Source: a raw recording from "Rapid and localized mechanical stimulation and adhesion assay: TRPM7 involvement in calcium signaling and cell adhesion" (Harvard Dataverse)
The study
The authors vibrate the gel beside cultured human umbilical vein endothelial cells (HUVECs) with a glass probe and record intracellular calcium. One series varies the gel coating; the other compares siRNA against the ion channel TRPM7 with non-targeting siRNA.

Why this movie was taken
It is one of many single-field recordings made to compare calcium between conditions; this one belongs to the non-targeting siRNA control (siRNA 2 days earlier). Gel: fibronectin-coated 20 kPa polyacrylamide, 37 C. Left: DIC. Right: same field, YPet/ECFP ratio of the Cameleon calcium sensor (higher = more calcium); log colours: blue <=1.5, cyan 2.0, green 2.7, yellow 3.7, red >=5. Brightness follows sensor fluorescence; colour in dim areas is unreliable. 40x widefield; about 0.4 µm per pixel (inferred). 26 frames over 0-643 s, unevenly spaced: 30 s apart to 150 s, a pause, then 237 s, 243 s, every 10 s to 313 s, then every 30 s. One stimulus is logged in the pause, between frames 6 and 7: per the paper, the probe was set 6 µm from the cell edge, vibrated at about 207 Hz and lifted. The vibration is not filmed and probe position is not logged. Fluorescence is smoothed and background-subtracted, without bleach or drift correction.

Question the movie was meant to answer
Does the calcium ratio in this control cell differ before and after the stimulus, and if so where and for how long?

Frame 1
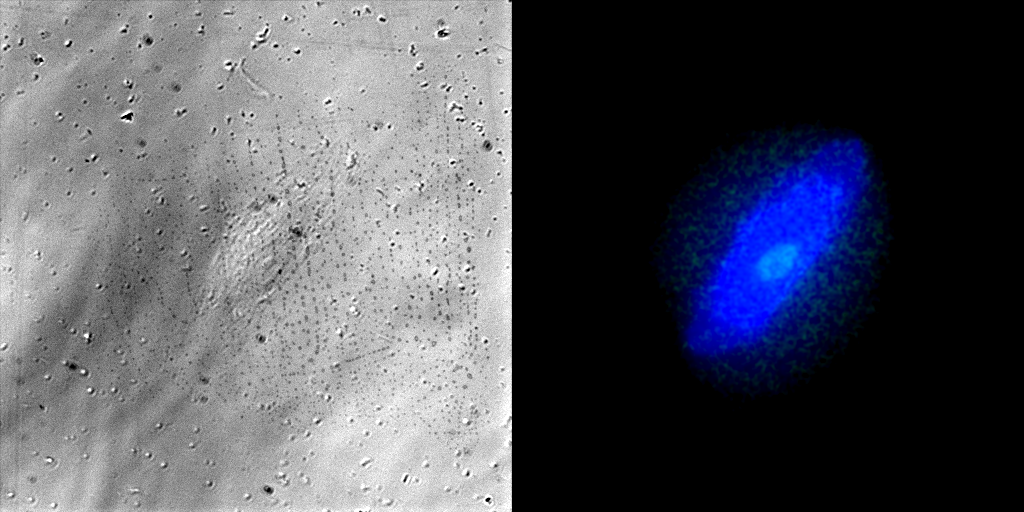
A single endothelial cell is at rest here, holding its cytosolic calcium low. The sensor ratio sits near the bottom of its range from one tapered end to the other, with no hot spot or wave. A resting cell maintains this by pumping calcium out across the plasma membrane and into the endoplasmic reticulum, leaving a steep inward gradient that any opened channel can exploit. Cameleon reports the level because calcium binding folds the protein and raises energy transfer from ECFP to YPet.

The cell is spread into a spindle about 110 µm long, presumably gripping the fibronectin through integrins linked to contractile actin. Gel vibration should pull on those adhesions. In endothelial cells, such force can open stretch-sensitive channels, and the entering calcium can be amplified by store release. TRPM7, a calcium- and magnesium-permeable channel, is the candidate tested in the study; non-targeting siRNA should leave it in place here.

An oval in the thick, granular cell body, probably the nucleus, reads modestly higher than the cytoplasm. That could be a real calcium difference, or the sensor behaving differently there, so it is best treated as part of the baseline. The faint halo beyond the cell is too dim to interpret.

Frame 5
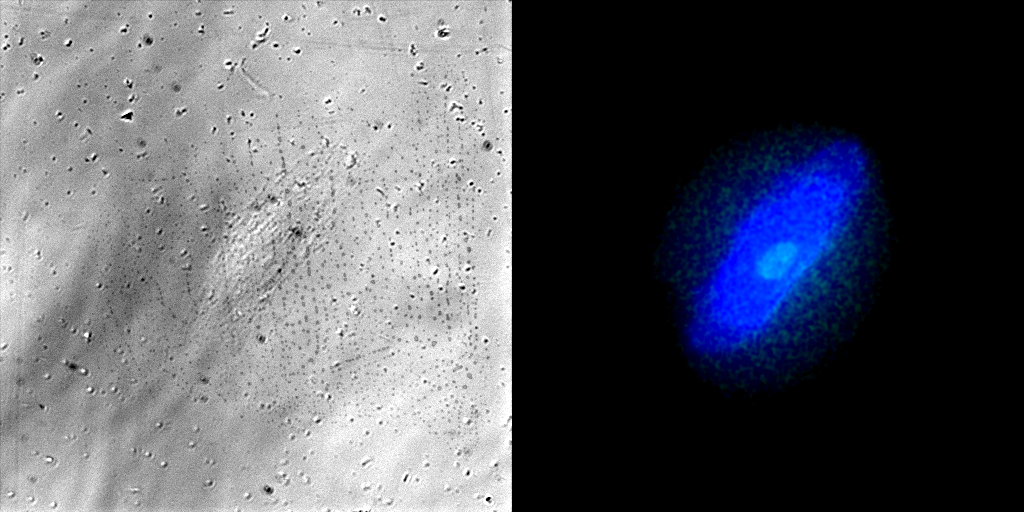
The cell is still holding calcium at rest, and it has not yet been vibrated: this is the fifth frame, about 120 s by the recording schedule. Through the first four frames the ratio stays low from tip to tip, with no wave or spontaneous spike. Leak into the cytosol and pumping out of it therefore seem balanced, although a transient shorter than the 30 s spacing could be missed.

In the latest frame the cytoplasm reads slightly higher, most clearly as a thin strip along one long flank. A small calcium entry there is possible, but a one-sided rim is also what a slight shift between the ECFP and YPet images would produce. One frame cannot decide, so I would not call it a response.

The probable nucleus keeps its modest excess throughout, supporting its treatment as baseline. The cell keeps its spindle outline, with no visible retraction, so its adhesions are probably holding.

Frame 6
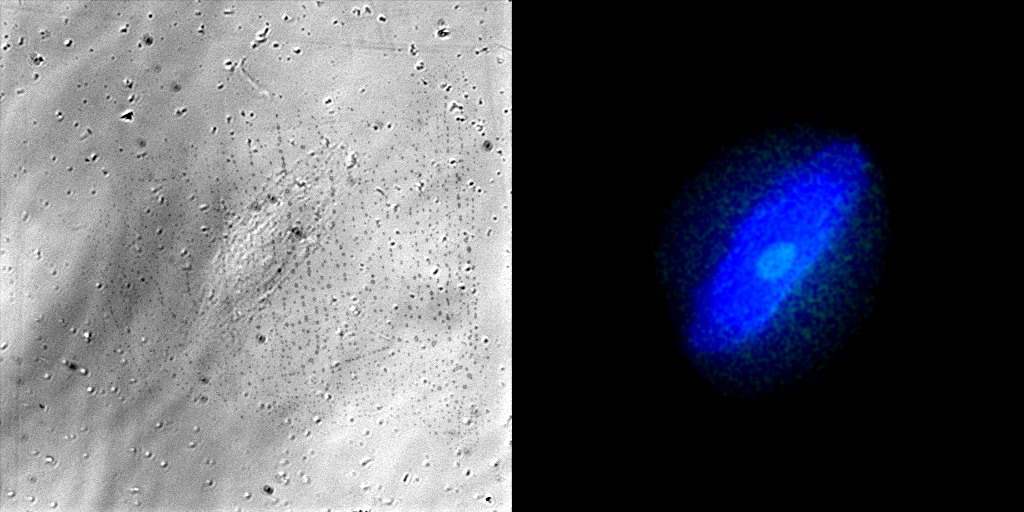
The endothelial cell reaches the end of its baseline still holding calcium low. This is the sixth frame, about 150 s by the recording schedule and the last before the vibration. No wave or spike has appeared in the 30 s since the previous frame, so channel leak and pump extrusion still seem close to balance.

The slightly raised strip along one long flank persists, at about 1.64 against 1.53 on the opposite flank. The same flank has read higher in every frame so far, by smaller amounts in the first four, while the opposite flank stays within its earlier range. Calcium from a brief opening at one edge would be expected to spread across the cell or be pumped away well within the 30 s between frames, so a tilt that simply persists looks more like an imaging tilt, such as a small shift between the ECFP and YPet images, than a new opening of channels. A weak standing gradient fed by continuing entry is not excluded.

The probable nucleus keeps its modest excess and the cell its outline. A later response should be judged against this tilted baseline, with a one-sided edge alone counting as weak evidence.

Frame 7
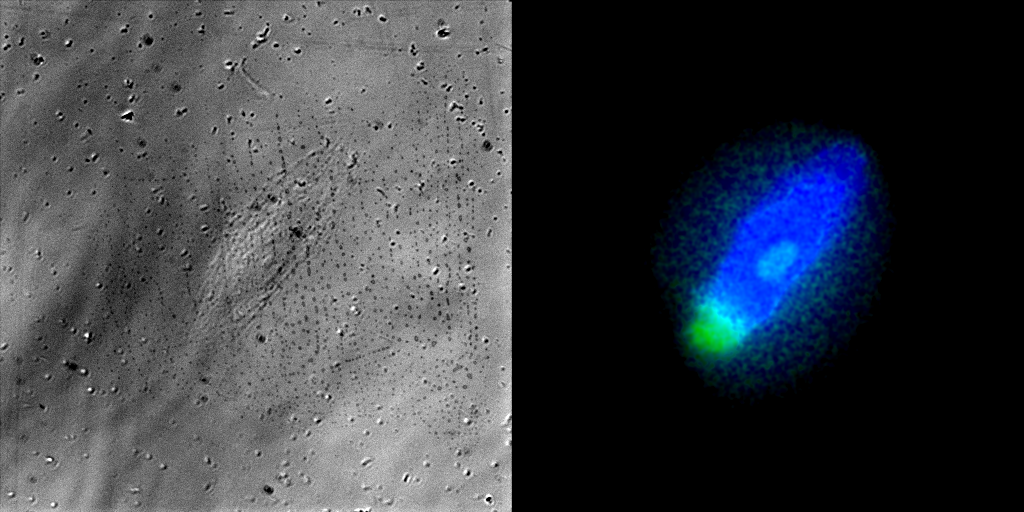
The endothelial cell now has a strong calcium rise confined to one tapered end. This is the first frame after the logged vibration, about 237 s by the schedule. The sensor ratio climbs from baseline to roughly 2.7 at that tip and falls steeply over about 20 µm, while the probable nucleus, the rest of the cell body and the far tip stay near rest. A channel shift cannot easily explain this, since the rise fills the tip's whole width and far exceeds the earlier flank tilt.

Calcium probably entered through force-opened channels there, perhaps with local store release. In an earlier study of HUVECs on vibrated gels, chelating external calcium abolished most responses, and blocking stretch-activated channels or emptying the stores made most of them local [PMC3203865]. TRPM7 is a candidate channel, but a spontaneous event or slight membrane damage is not excluded. The tip may have been nearest the probe, whose position is unlogged. The cell keeps its spindle outline, without clear retraction.

The steep gradient means either that the signal is young or that buffers and pumps are restraining it.

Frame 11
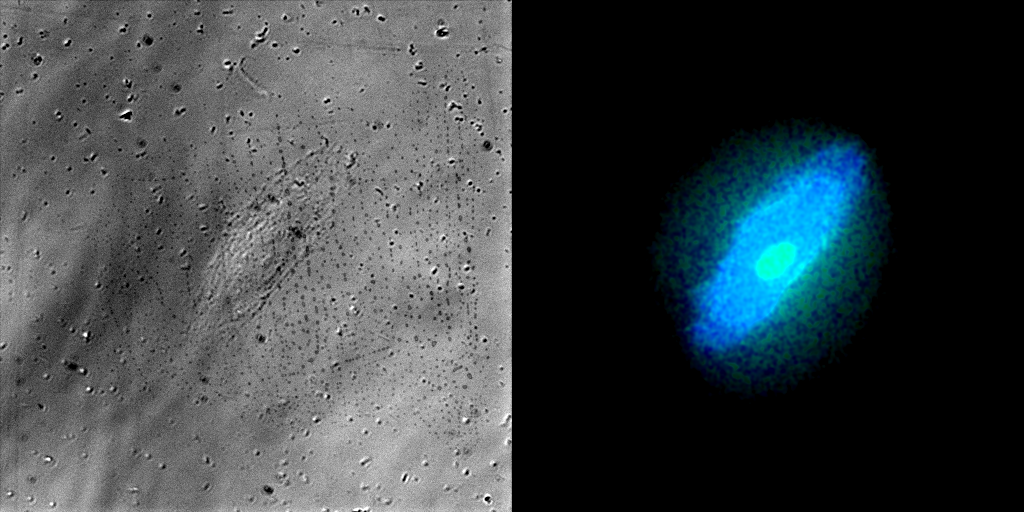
The endothelial cell is turning a local calcium burst into a weaker, cell-wide rise. By the recording schedule this interval covers about 237 to 273 s. The tip signal falls sharply within the first 6 s, while the adjoining cytoplasm rises in a gradient reaching past the nucleus, so the steep gradient seen earlier was probably a young signal. By 253 s the far end is raised too and the tip is close to the body's level; the tip flickers slightly upward at 263 s and is below the body at 273 s.

The ratio excess summed over the whole cell roughly doubles as the tip subsides, so spreading from the tip alone does not explain the rise. Store release or entry elsewhere probably contributes, as in other vibrated HUVECs whose global responses needed filled stores and PLC [PMC3203865]. No sharp wave crest appears. The body reaches about 1.85 and the probable nucleus 2.1; its excess grows in rough proportion, plausibly as calcium enters through its pores. The dim halo rises by the same amount as the body, as scattered sensor light would; a background error should alter it far more.

The tip that fired also starts to draw in, its edge retreating by 1 to 2 µm while the far end stays put. Calcium-driven actomyosin contraction or weakened adhesion could do this.

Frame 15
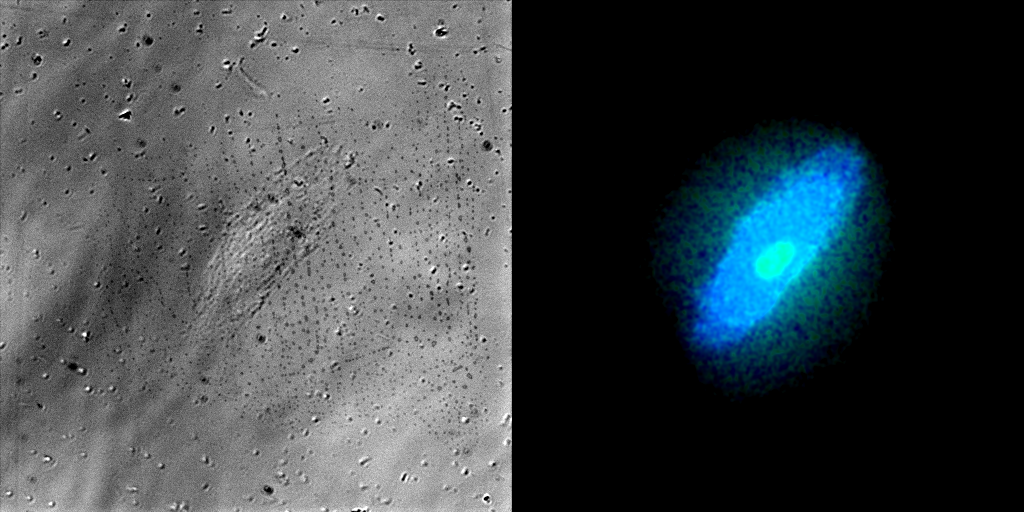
The endothelial cell has stopped raising its calcium and is holding a modest plateau. By the recording schedule this interval covers about 273 to 313 s. The cytoplasm of the body stays near 1.85 and the probable nucleus near 2.1, with only frame-to-frame flicker. The climb seen earlier has therefore levelled off, but the cell has not returned to its resting level.

Free calcium is normally cleared within tens of seconds once its sources close. A level that persists after the tip burst suggests that continuing entry, perhaps store-operated or through channels such as TRPM7, now balances pumping into the endoplasmic reticulum and out of the cell. The ratio alone cannot identify the source, and slow release of calcium from the sensor could prolong the signal a little.

Both tapered ends read lower than the body, as they did at rest, but they too stay above their resting level. No second burst appears at the tip that responded. The local response was thus brief, while the cell-wide rise outlasts it. The tip keeps drawing in, now by less than 1 µm, and the far end begins to follow, as expected if raised calcium sustains contraction.

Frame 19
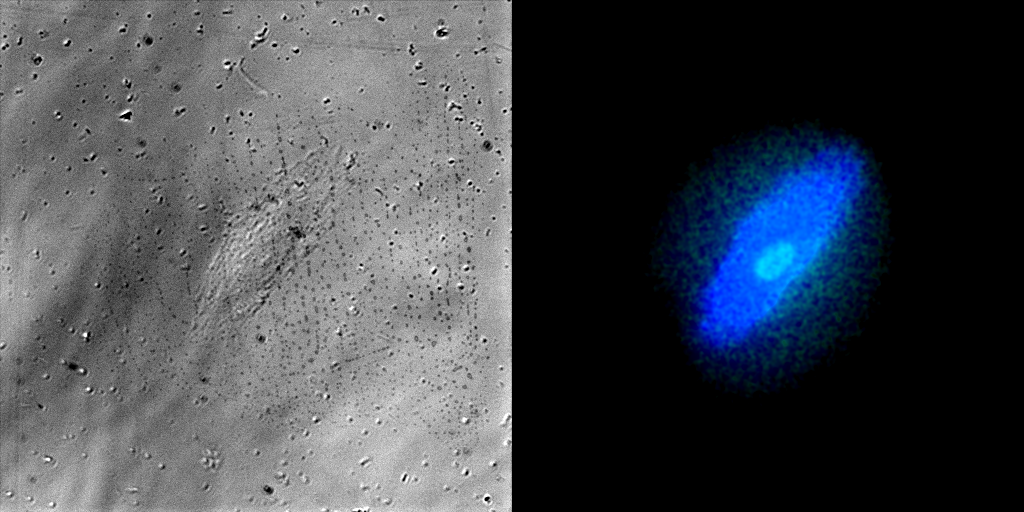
The endothelial cell is now clearing its raised calcium, so removal exceeds supply. By the recording schedule this interval covers about 313 to 433 s. The body slides from about 1.85 to roughly 1.7 along its whole length, with the largest step in the last 30 s, and no tip fires again.

Calcium pumps probably carry the excess into the endoplasmic reticulum and out across the plasma membrane. They would normally work faster than this once entry stopped, so the source probably dwindled over minutes rather than shutting at once. The plateau was therefore a temporary balance.

The probable nucleus falls in step, from about 2.1 to just below 1.9. Its excess shrinks in rough proportion to the cytoplasmic signal, consistent with exchange through its pores and a sensor that reads a little higher there. The reversal argues against steady one-way drift as the cause of the rise. The dim halo fades by a similar amount, as scattered light from the cell should.

Both ends keep drawing in, each by about 1 µm, so the shortening continues although calcium is falling. Contraction and adhesion turnover can outlast the calcium signal. Full return to rest is not yet certain.

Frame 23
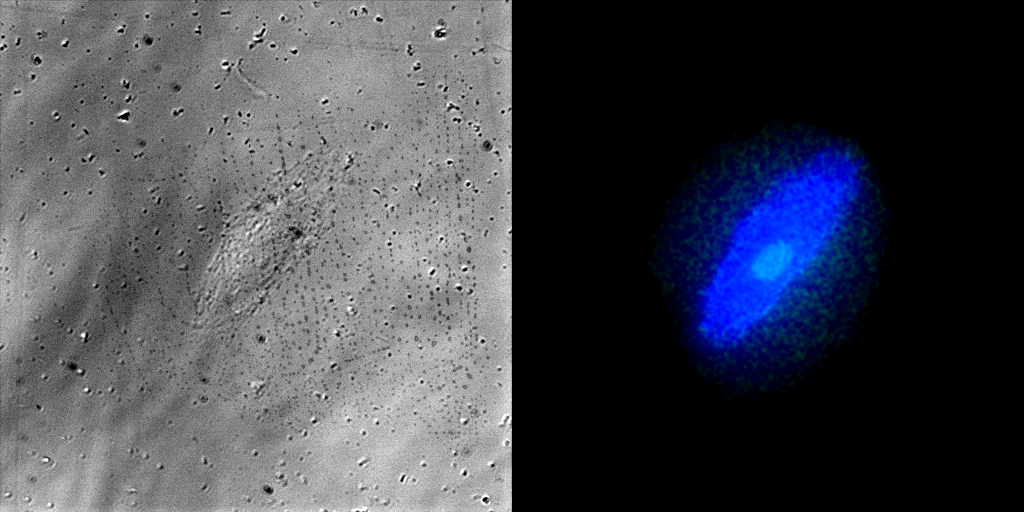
The endothelial cell is still lowering its calcium and is approaching its resting range. By the recording schedule this interval covers about 433 to 553 s. The body slips from roughly 1.7 to about 1.6, pausing around 490 s before easing down again, so the decline is slower than in the previous two minutes. Slowing is expected as pumps find less excess calcium to remove while a small leak continues, though a dwindling entry pathway would look similar.

The probable nucleus drops from just below 1.9 to roughly 1.8, staying about a tenth above the cytoplasm. A roughly proportional excess fits a nucleus that follows the cytosol and a sensor that reads higher there; in HeLa cells, nuclear and cytosolic calcium were similar at rest and during stimulation [PMC8467696]. Neither tip fires again, so the local burst remains a single observed event.

The cell-wide rise has therefore taken more than five minutes from the first post-stimulus frame to fade. Uncorrected bleaching could contribute to so small a late slope. Both ends draw in by nearly another micrometre. DIC now shows the surface ridges bunched up at the tip that fired, ending short of the earlier outline, so the cell has shortened a little while staying attached.

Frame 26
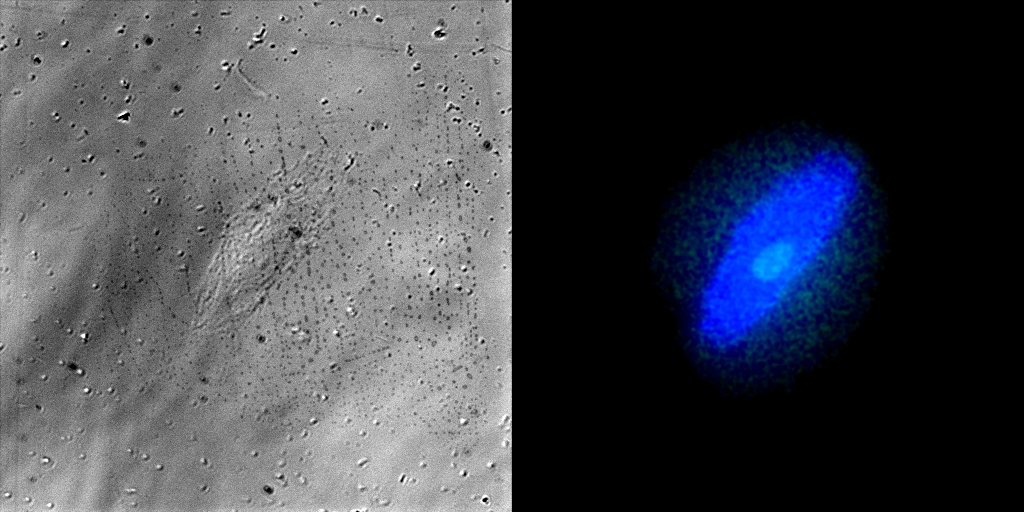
The endothelial cell has stopped lowering its calcium and has settled near rest, so leak and removal are again roughly balanced. By the schedule this interval covers 553 to 643 s. The body dips slightly, then edges back to about 1.6, against 1.54 to 1.58 before the stimulus. That movement is no larger than earlier flicker, so I would not call it a second response. The probable nucleus stays near 1.75 with its usual excess, and neither tip fires. The tip that fired has stopped withdrawing, while the far end draws in slightly more.

For the question asked, this control cell does differ after the stimulus. It shows a strong rise at one tip that is largely gone within about 20 s of the first post-stimulus frame, then a weak cell-wide elevation that fades over roughly five minutes. The final level is close to baseline, though uncorrected drift prevents calling recovery exact. One cell with TRPM7 presumably intact cannot show that the channel carried the calcium.

The cell ends spread and attached but nearly a tenth shorter than at the start, with most of the loss after the stimulus. Its recovery of low calcium argues against severe membrane damage.

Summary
A resting endothelial cell balances calcium leak against pumping into the endoplasmic reticulum and out across the plasma membrane. By the recording schedule, this cell kept its ratio low, with no spike, from 0 to 150 s. In the first frame after the logged vibration (237 s), one tapered end had risen to about 2.7 while the rest stayed near baseline, so calcium probably entered or was released there. The tip fell sharply by 243 s and was below the body by 273 s. Meanwhile the cytoplasm rose to about 1.85 and the probable nucleus to about 2.1. The excess summed over the cell roughly doubled as the tip subsided, so spreading from the tip alone does not explain it; store release or entry elsewhere probably helped. The level plateaued to 313 s, then fell to about 1.6 by 553 s as removal outpaced supply. From then to 643 s the cell stayed near rest. The tip that fired began to withdraw as its calcium spread, the far end followed later, and the cell ended nearly a tenth shorter.

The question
Partly answered. The ratio does differ: frames 1-6 show a low baseline, frame 7 (237 s) a strong rise at one tip, and frames 8-11 its collapse with a weaker cell-wide rise. Frames 11-15 show the plateau and frames 15-23 the decline; frames 23-26 are near baseline. The tip signal is largely gone about 20 s after first being seen, and the cell-wide rise fades over about five minutes. Onset and peak may lie in the unfilmed 150-237 s gap, so true durations are unknown. Causation is likely but unproven. The weak elevation looks real: the dim halo changes by the same amount, as scattered sensor light should, whereas a background error would alter the halo far more. Two other control cells from this dish rose only slightly (about 0.1 to 0.2) and slowly after the stimulus, so this strong local burst is not typical of every control. One control cell cannot implicate TRPM7.

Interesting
The local burst precedes a slower rise elsewhere, which could mean tip entry followed by store release or store-operated entry. I am fairly sure of the sequence, unsure of the mechanism. In earlier vibrated HUVECs, global responses needed external calcium, filled stores and PLC [PMC3203865]. Removing external calcium, depleting stores with thapsigargin or blocking Orai in cells that show this two-step pattern would separate the sources.

The probable nucleus reads about a tenth above the cytoplasm throughout and rises and falls with it. Because the excess is roughly proportional rather than fixed, it may reflect sensor behaviour in the nucleus rather than more calcium. A nuclear dye, nucleus-targeted sensors and calibration with ionomycin at clamped calcium would test this.

The cell shortens from about 98 to 90 µm, mostly after the stimulus. The sensor edge and the DIC edge move in together at both ends, while cytoplasm further in does not dim, so bleaching alone is unlikely. The responding tip goes first, which fits calcium-driven actomyosin contraction or local loss of adhesion. Traction force measurement, myosin inhibition and unvibrated cells under equal illumination would decide.

